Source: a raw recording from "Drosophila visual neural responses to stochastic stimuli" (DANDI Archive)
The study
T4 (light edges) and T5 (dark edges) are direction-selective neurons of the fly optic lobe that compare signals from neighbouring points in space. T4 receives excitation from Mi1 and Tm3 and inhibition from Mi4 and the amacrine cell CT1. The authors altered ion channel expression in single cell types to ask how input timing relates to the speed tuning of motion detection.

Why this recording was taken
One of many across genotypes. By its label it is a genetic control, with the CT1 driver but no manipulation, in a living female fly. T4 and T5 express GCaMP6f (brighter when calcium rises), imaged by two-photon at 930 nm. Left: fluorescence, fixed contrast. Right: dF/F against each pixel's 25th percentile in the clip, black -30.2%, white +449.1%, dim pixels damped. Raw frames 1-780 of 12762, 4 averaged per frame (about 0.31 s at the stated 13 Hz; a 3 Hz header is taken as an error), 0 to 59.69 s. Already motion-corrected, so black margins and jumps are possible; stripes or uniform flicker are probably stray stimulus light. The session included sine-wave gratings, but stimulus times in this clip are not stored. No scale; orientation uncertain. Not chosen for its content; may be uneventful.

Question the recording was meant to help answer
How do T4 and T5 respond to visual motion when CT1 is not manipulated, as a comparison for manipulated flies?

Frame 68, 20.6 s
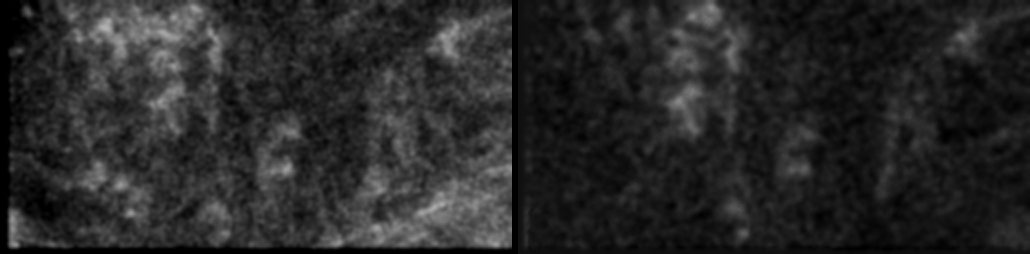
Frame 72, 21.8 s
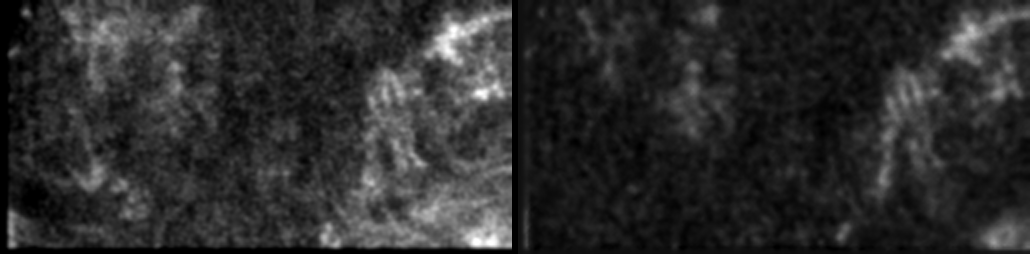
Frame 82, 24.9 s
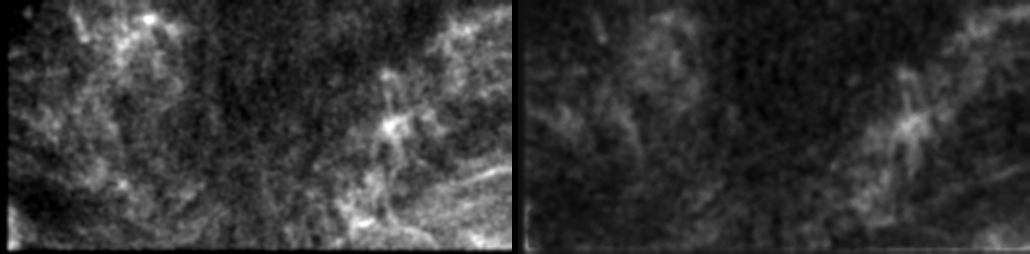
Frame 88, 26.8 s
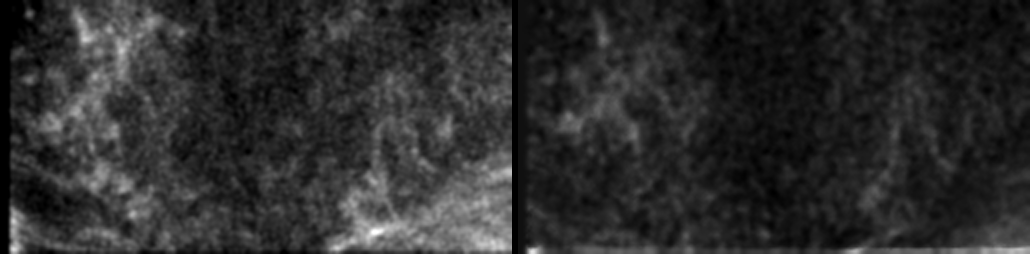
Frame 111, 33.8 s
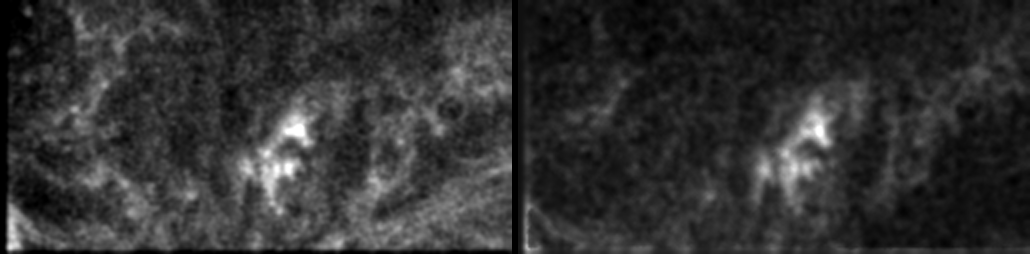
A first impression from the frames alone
Ordered pulses between paired sweeps could be the fly's own eye movement sliding a screen border over the cells. Frames show pulses at about 13.8, 15.4, 16.9, 18.8, 19.7 and 20.9 s and again at 37.2, 39.1 and 41.2 s, with the strongest signal often stepping outward about 0.3 s later. The interval is irregular, about 1-2 s, and the pulses fall between the first and second sweep of each pair, not in the quiet periods at about 27-32 and 50-56 s. Established knowledge: flies can move their retinas with muscles even when the head is fixed. Inference: if the screen differs in brightness from its surround only between the two sweeps, small eye movements would drag that border across a few receptive fields in order. That would explain fixed sites, ordered steps, irregular timing and dependence on the interval, without any moving stimulus.

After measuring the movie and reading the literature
Irregular motion-cell pulses while the screen seems bright
In one fly of six, a small patch of motion-detecting neurons gave irregular pulses every one to two seconds while the screen was probably bright; whether the fly's own eye movement caused them was not tested, because eye position was never recorded.

The decisive test cannot be run: eye position, leg movement and stimulus times were not recorded for this clip. What follows separates what is seen from what is inferred.

Seen, in 1 fly of 6: a small upper-left patch of T4/T5 processes brightens in 8 clear group pulses over two intervals, with fast fluctuation of about 16 grey levels against 4-7 in quiet periods. Within the patch a lower site follows the top site by about one frame (r 0.76, chance 95% 0.44). The centroid steps left in 7 of 7 automatically found onsets, but weak quiet-period onsets do so in 8 of 10, so only the downward step (6 of 7 against 2 of 10) and the site lag support an order. Hand-picked onsets gave 9 of 9 left. Movement of tissue in the plane does not explain the pulses.

The setting: all six flies share one sweep timetable. In 3 of 5 other flies the darkest image parts are clearly brighter between paired sweeps than outside them. A bright screen in those intervals is inferred; it supports the reader's premise, not the eye-movement cause.

Stimulus or fly? Pulses do not repeat at the cycle length. None of five flies shows a comparable train, and none matches in the second interval; in the first, two just reach chance's upper edge. Peaks near 37.2-37.5 s occur in several flies, so that pulse may be partly stimulus-related. A programmed cause is less likely, not excluded.

Distant blocks join: 15 on the right side within one frame, against at most 8 in shifted controls (p 0.05, limited by 19 shifts; weaker at strict zero lag for the group, p 0.10). A shared eye movement predicts this, and so does a leg or a stimulus. Against it, the middle group is anti-phase, and PMC10103069, the nearest paper opened, saw only weak opposite-sign HS/VS responses to eye movement under uniform light, though it found clear ones before a static grating.

Could processing make it? Averaging four raw frames blurs timing to 0.31 s and could alias faster events, so interval and order are coarse; it cannot create a local rise. The projection is a single plane, so axial movement remains possible. The excerpt covers 780 of 12762 raw frames, so recurrence later is unknown, as is why only this fly shows it.

Verdict: pulses confirmed; bright interval supported; eye movement untested, about 28-30%. The source paper could not be opened. Eye and leg video with a held bright screen and masked border, at full 13 Hz, would decide.

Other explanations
1. Programmed stimulus, about 22%. For: the sweep cycle is programmed; first-interval correlations with other flies touch chance level's upper edge in two of five, one of which (rec_15982931) has 28 bad frames. Several flies have some peaks near 37.2-37.5 s (main, rec_15982779, rec_15982643, rec_15982625), so that one pulse may be partly stimulus-related. Against: 0 of 5 match in the second interval. The two cycles' sweeps differ in direction and alignment is only good to about 0.6 s, so it is not excluded. 
2. Leg or antenna before the bright screen, about 20%. For: would be irregular, local, ordered and need light. No test possible. 
3. Brightness-dependent internal bursting of these cells or their inputs, about 22%. For: quiet in the dark intervals, confined to one fly, middle group anti-phase. Against: distant blocks take part within one frame. 
4. Axial motion, flicker or processing, about 6%. In-plane motion and a single global flicker are measured against; axial motion is not. The quiet-pixel floor does correlate with the pulses at one-frame offsets (-0.43 in interval 1; +0.53 and -0.28 in interval 2), inconsistently in sign.

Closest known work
PMC10103069 (opened) is nearest: tethered flies make spontaneous retinal saccades, often under 1 degree, and HS/VS cells respond direction-selectively before a stationary grating. Same: self-generated retinal shifts can drive motion neurons with no stimulus motion. Differs: electrophysiology of tangential cells with eye tracking; with uniform light they found weak opposite-sign responses. Left as new, if the reading is right: T4/T5 calcium, local sites and ordered pulses, in 1 fly without eye tracking. PMC5584993 and PMC8894348 (abstracts only): photoreceptor microsaccades evoked by light change; these pulses occur while the light floor is steady. PMC8371135 (abstract only): T5 contrast-opponent receptive fields; no self-generated pulses in the abstract.

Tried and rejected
In-plane motion as cause: no correlation. Single global flicker: neighbouring group anti-phase, floor not in step at zero lag (-0.16, +0.22). Repeat of one sequence across the two intervals: no peak at 23-24 s; the best values in the scanned range are 0.27-0.32 at 21.8-22.2 s. Best-block search in other flies: not discriminating, shifted nulls scored as high. Leftward step as proof of order: rejected as unspecific after a quiet-period control gave 8 of 10. Single remote sites (0.61 and 0.46) were hand-chosen and uncorrected, so replaced by the map-wide test. First registration script failed, replaced. First variance comparison was contaminated by sweep tails and black frames, so windows were tightened.

